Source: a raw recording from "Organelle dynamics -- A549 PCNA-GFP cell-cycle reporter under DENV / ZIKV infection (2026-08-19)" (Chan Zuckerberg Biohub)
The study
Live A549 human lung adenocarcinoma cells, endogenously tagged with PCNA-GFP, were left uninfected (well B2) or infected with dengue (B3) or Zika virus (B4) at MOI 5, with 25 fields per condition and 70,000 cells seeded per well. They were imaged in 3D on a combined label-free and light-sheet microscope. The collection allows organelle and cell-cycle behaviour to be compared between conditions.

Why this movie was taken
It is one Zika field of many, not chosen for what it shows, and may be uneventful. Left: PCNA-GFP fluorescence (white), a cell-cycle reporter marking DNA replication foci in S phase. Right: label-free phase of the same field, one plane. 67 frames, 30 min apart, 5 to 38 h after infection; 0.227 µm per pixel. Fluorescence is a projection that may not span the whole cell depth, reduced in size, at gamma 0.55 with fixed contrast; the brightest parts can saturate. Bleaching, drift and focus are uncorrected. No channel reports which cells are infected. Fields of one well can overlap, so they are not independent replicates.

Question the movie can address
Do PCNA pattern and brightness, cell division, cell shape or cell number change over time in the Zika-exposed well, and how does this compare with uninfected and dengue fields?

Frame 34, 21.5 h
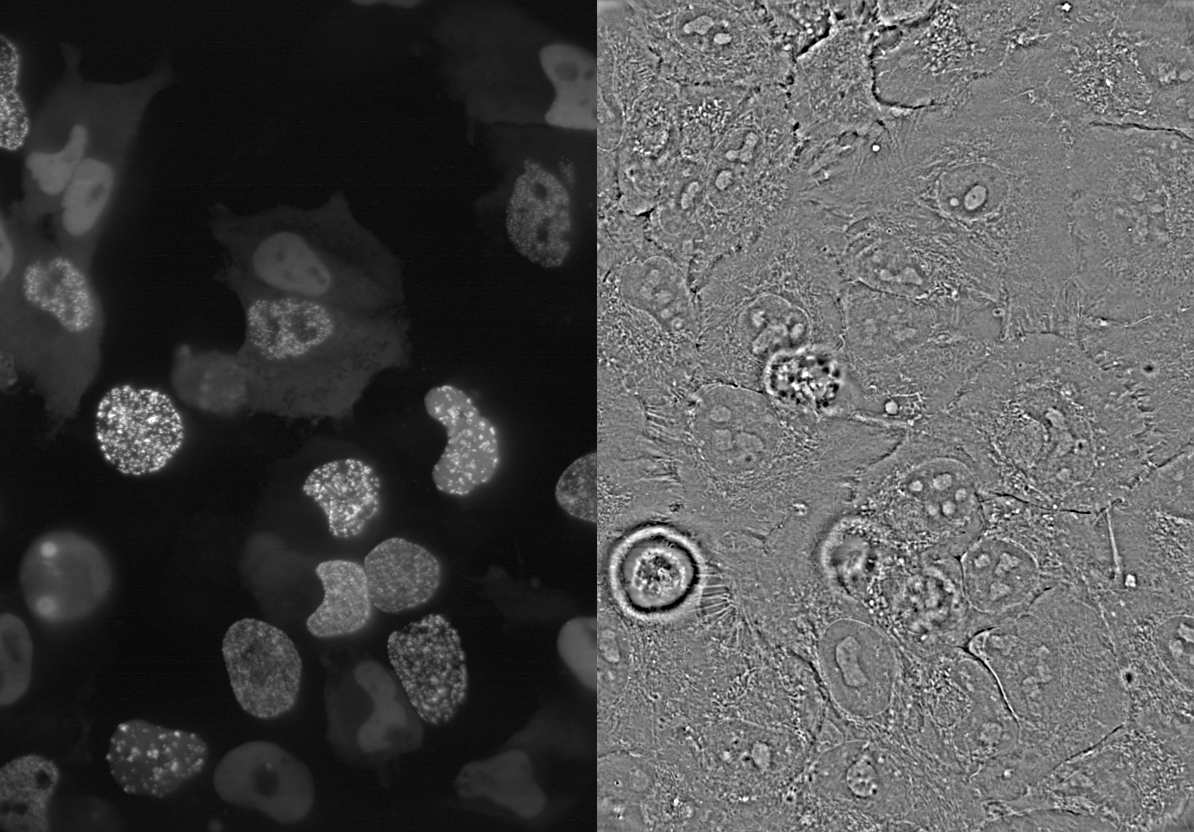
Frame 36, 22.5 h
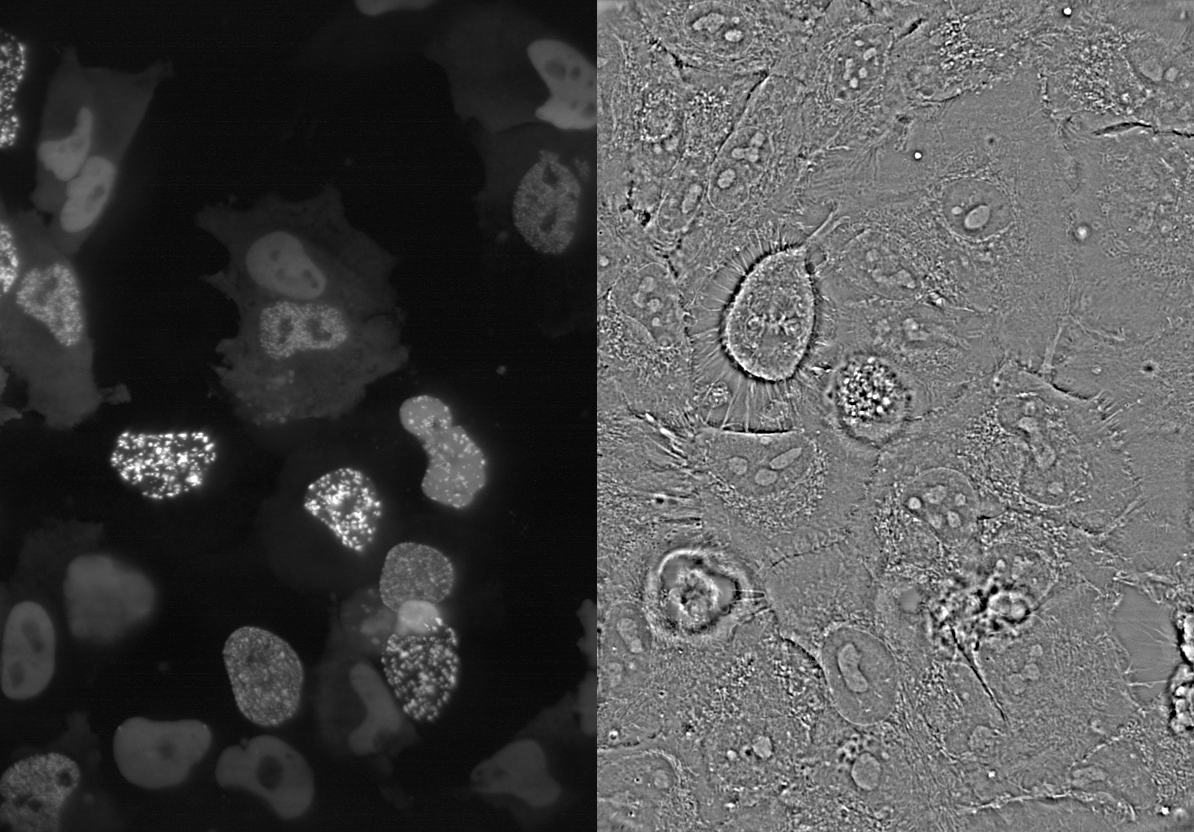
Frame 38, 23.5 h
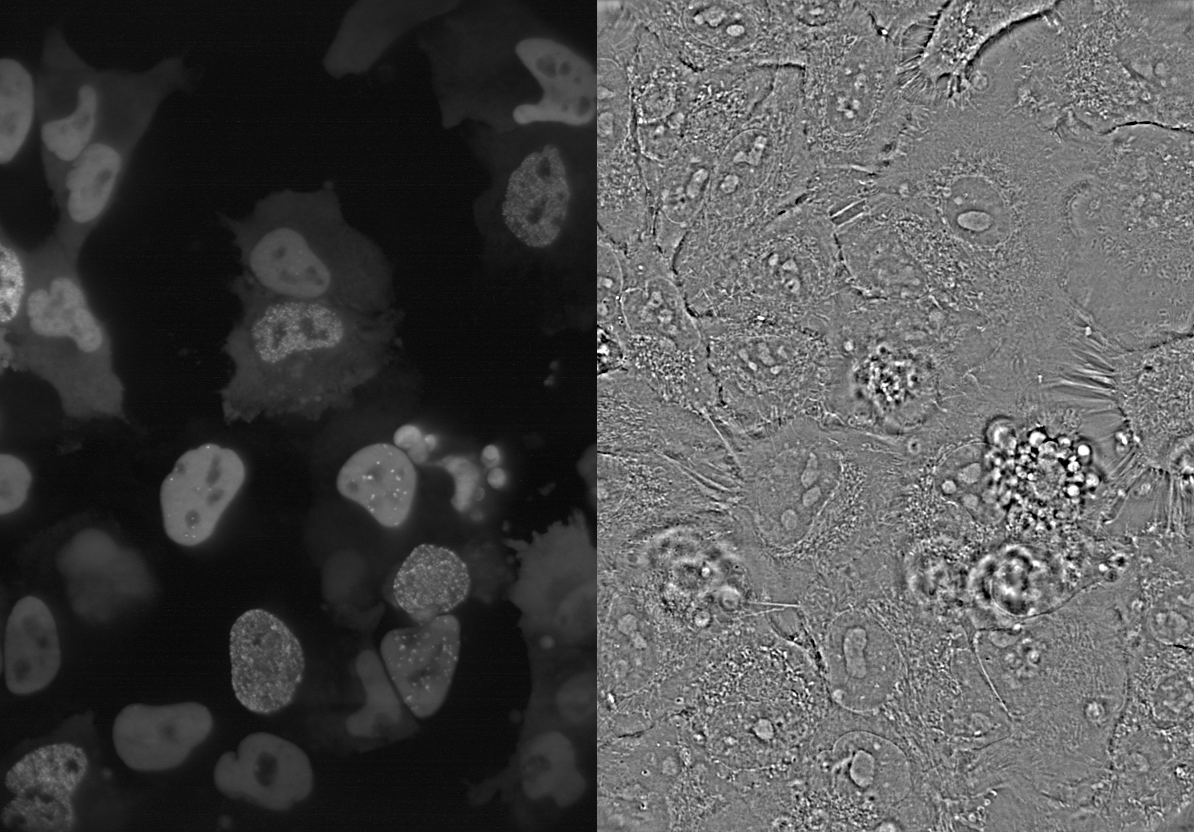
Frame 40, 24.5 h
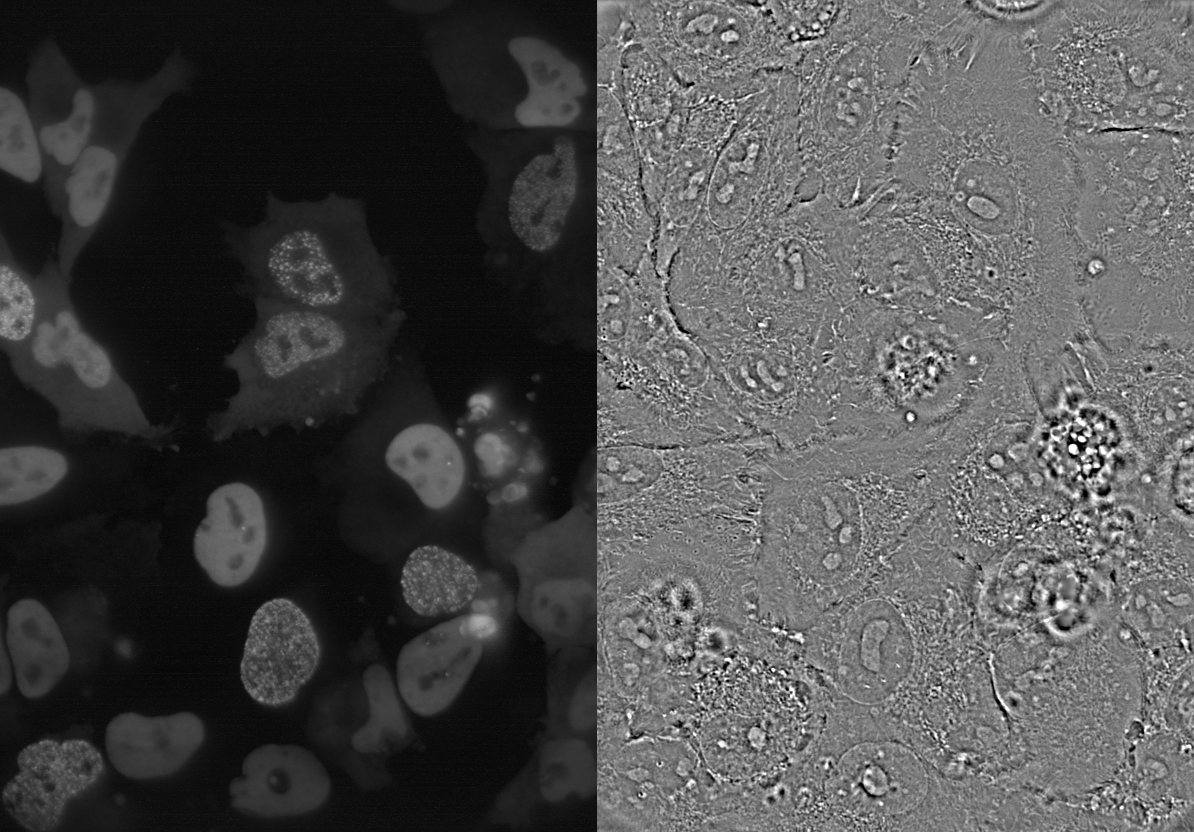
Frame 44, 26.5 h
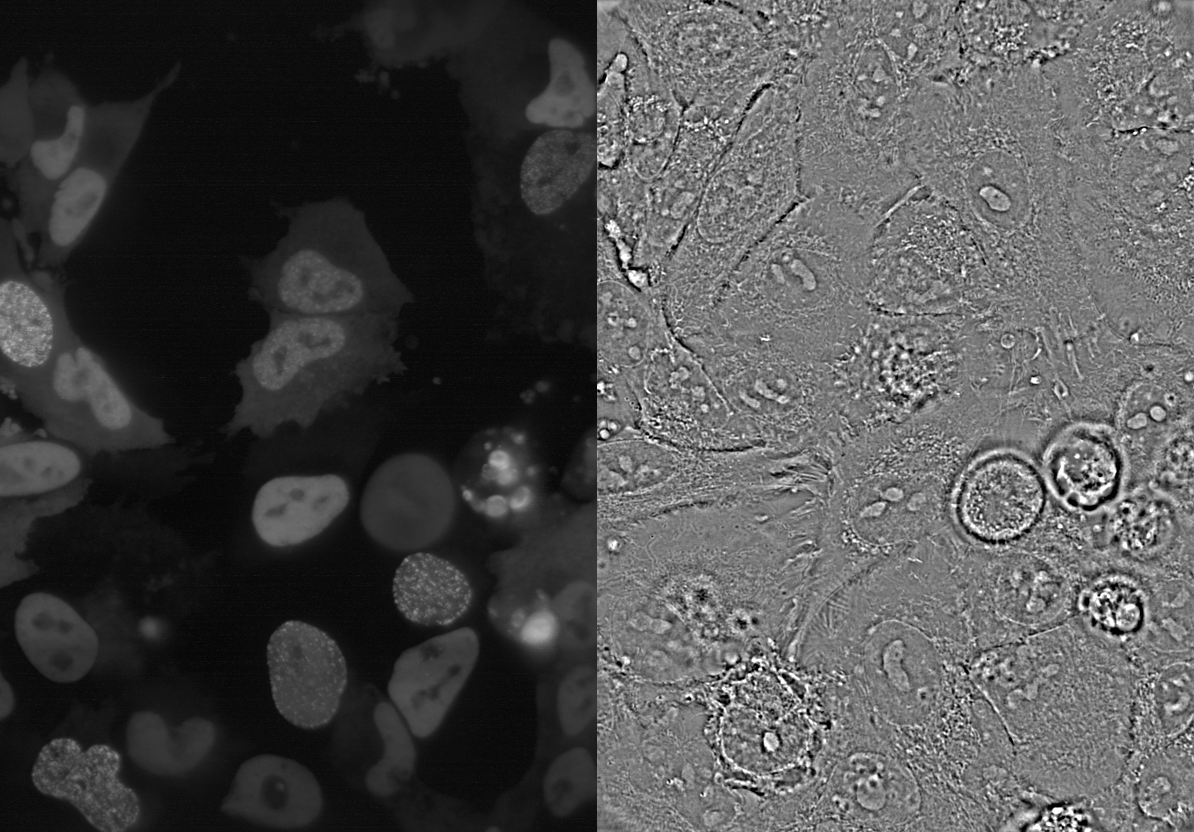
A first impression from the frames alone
A nucleus loads PCNA throughout, unloads it within about 2.5 h, becomes notched and then dies. Seen: this smooth nucleus fills with coarse foci by 20.5-21 h, is largely smooth by 23 h, is deeply notched at 23.5-26.5 h, and its cell collapses by 27 h. Other S phases here last about 15 h or more, so a complete S phase is very unlikely. Inference: S phase may have been aborted with clamps unloaded, or the foci may be a transient repair or stress response. An aborted S phase before death would tie a replication fault to this death, unlike the general pattern.

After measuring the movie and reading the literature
One S phase stops early, before cell death
In a Zika-exposed well, one newly divided cell began to show DNA-copying sites, lost them after about two and a half hours instead of the usual 12 to 16, kept an intact notched nucleus for four hours and then died, but what caused this is untested.

What cannot be settled here comes first. No channel shows DNA synthesis, DNA damage or infection, and the raw z-stacks are not available. An abandoned S phase is therefore inferred from PCNA pattern alone, in one firm Zika-well nucleus.

A cell seen rounding near 12.5 h after infection shows a burst of PCNA foci at 20.5 h. Uninfected nuclei start S phase in the same way: coarse clusters soften for two to four hours, then grow into large late-S foci that switch off together after about 14-16 h. The target follows only the start. Its foci last through 22.5 h, are nearly gone at 23 h, and have not returned when the cell blebs and collapses at 27 h.

The protein did not leave at that step: total nuclear PCNA is 729, 730, then 717, while the diffuse fraction returns to its pre-S value. The rim stays as sharp as before S, and blurring cannot reproduce the change without softening it. A reduced projection could still hide very fine foci, and the focal index stays slightly above its pre-S level. Notching starts around 22 h, during the focal phase. Neighbouring notched nuclei survive for hours without entering S, so a notch does not predict death.

Is it general? Among S-phase onsets followed for at least six frames, about 7 of 24 in the infected wells lost their early pattern, against 0 of 10 in uninfected fields. This count is post hoc, unblinded, from one well per condition, and not statistically secure; an automated scan looked stronger until its false detections were removed. Several facts cut against a simple rule. Only two of the seven were seen to die soon afterwards. One ZIKV nucleus dipped to a similar focal index and then finished S phase. Another cell in the same field died with its foci still present.

My reading is that this nucleus entered S phase and stopped early, most likely within a stress or dying programme. A primary replication fault is possible but no better supported than failing energy, nucleotide or protein supply. The nearest opened paper shows that hydroxyurea dissolves live PCNA foci rapidly and reversibly; another shows Zika driving damaged neural progenitors into faulty mitosis without checkpoint activation. What is left as new is modest: the same kind of focal loss without a drug in a flavivirus-exposed well. EdU, γH2AX and a viral marker, scored blind across all 25 fields per well, would decide it.

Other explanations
(a) Normal early-S relaxation into foci too fine to detect: fits the fall 0.22 to 0.17 and the residual FI 0.09, and ZIKV 0130 #33 shows a deep dip can recover; does not fit the one-frame drop to 0.107 with diffuse fraction back to pre-S. 18%. 
(b) Transient repair or stress foci in a non-S cell: onset pattern, PCNA rise and timing after mitosis match S entry; no damage reporter. 8%. 
(c) Focus, projection or display: the supplied movie is a projection that may not span the cell, reduced in size, so very fine or out-of-slab foci could be missed. The blur control on f34, sharp rim and sharp neighbours argue against it. 4%. 
(d) Identity swap: under 1%. 
Cause, separate from event: general pre-death collapse (energy, nucleotides, translation) is at least as likely as a primary replication fault. Phototoxicity is not excluded, though the uninfected wells share the imaging protocol.

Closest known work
Nearest opened: PMC11765805 (passages). Hydroxyurea rapidly dissolves live PCNA foci in HeLa, PC3 and DU145 cells, reflecting the drop in DNA synthesis, with restart on release. Same: foci dissolve while PCNA persists. Different: drug, reversible, no virus. Left as new: the same kind of loss arising without a drug in a flavivirus-exposed well, before a death, in one firm ZIKV cell. 
PMC9093132 (opened passages): ZIKV in human neural progenitors gives γH2AX (clearest at 21-24 h) and mitotic catastrophe without ATM, ATR, Chk1 or Chk2 activation. Different: faulty mitotic entry, not abandoned S phase; this argues against assuming a checkpoint response. 
Abstracts only, not opened: PMC7619400 (without the checkpoint, PCNA/RFC depletion, unfinished S phase, death); PMC10653888 (p-eIF2α peaks at 24 h, translation arrest only with DENV4, against simple translation arrest under ZIKV); PMC5464964 (endogenous PCNA reporter).

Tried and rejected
Automated scan for focal episodes ending without a late-S peak: 0 of 11 ends in two uninfected movies, 17 of 50 in four infected-well movies (Fisher p = 0.025). The image check rejected most of the 17 as debris, tracker jumps, true late-S ends or flicker, leaving about 6 (ZIKV109 #32; DENV #24, #35, #43, #78; ZIKV130 #51). The raw p must not be used; with 6 the contrast is not significant. The 11 uninfected ends were not each checked by eye, the scan missed cases found by hand, and the reviewer was not blinded. 
DENV #24 and #35 lost mid-S foci together at f27 and died near f33; their onset was not caught, so they are not in the 7 of 24. DENV #49 was dropped because its track ended before the smooth stage. The lower nucleus of the central pair fades only to FI 0.13 and stays mottled until death, so it is not counted as lost. The apparent uninfected short episode (UN36 #38) and ZIKV130 #40 were tracker jumps. Another main-movie cell (two adjoining nuclei) kept foci about 9-10 h and died with foci present, so loss of foci is not required for death.

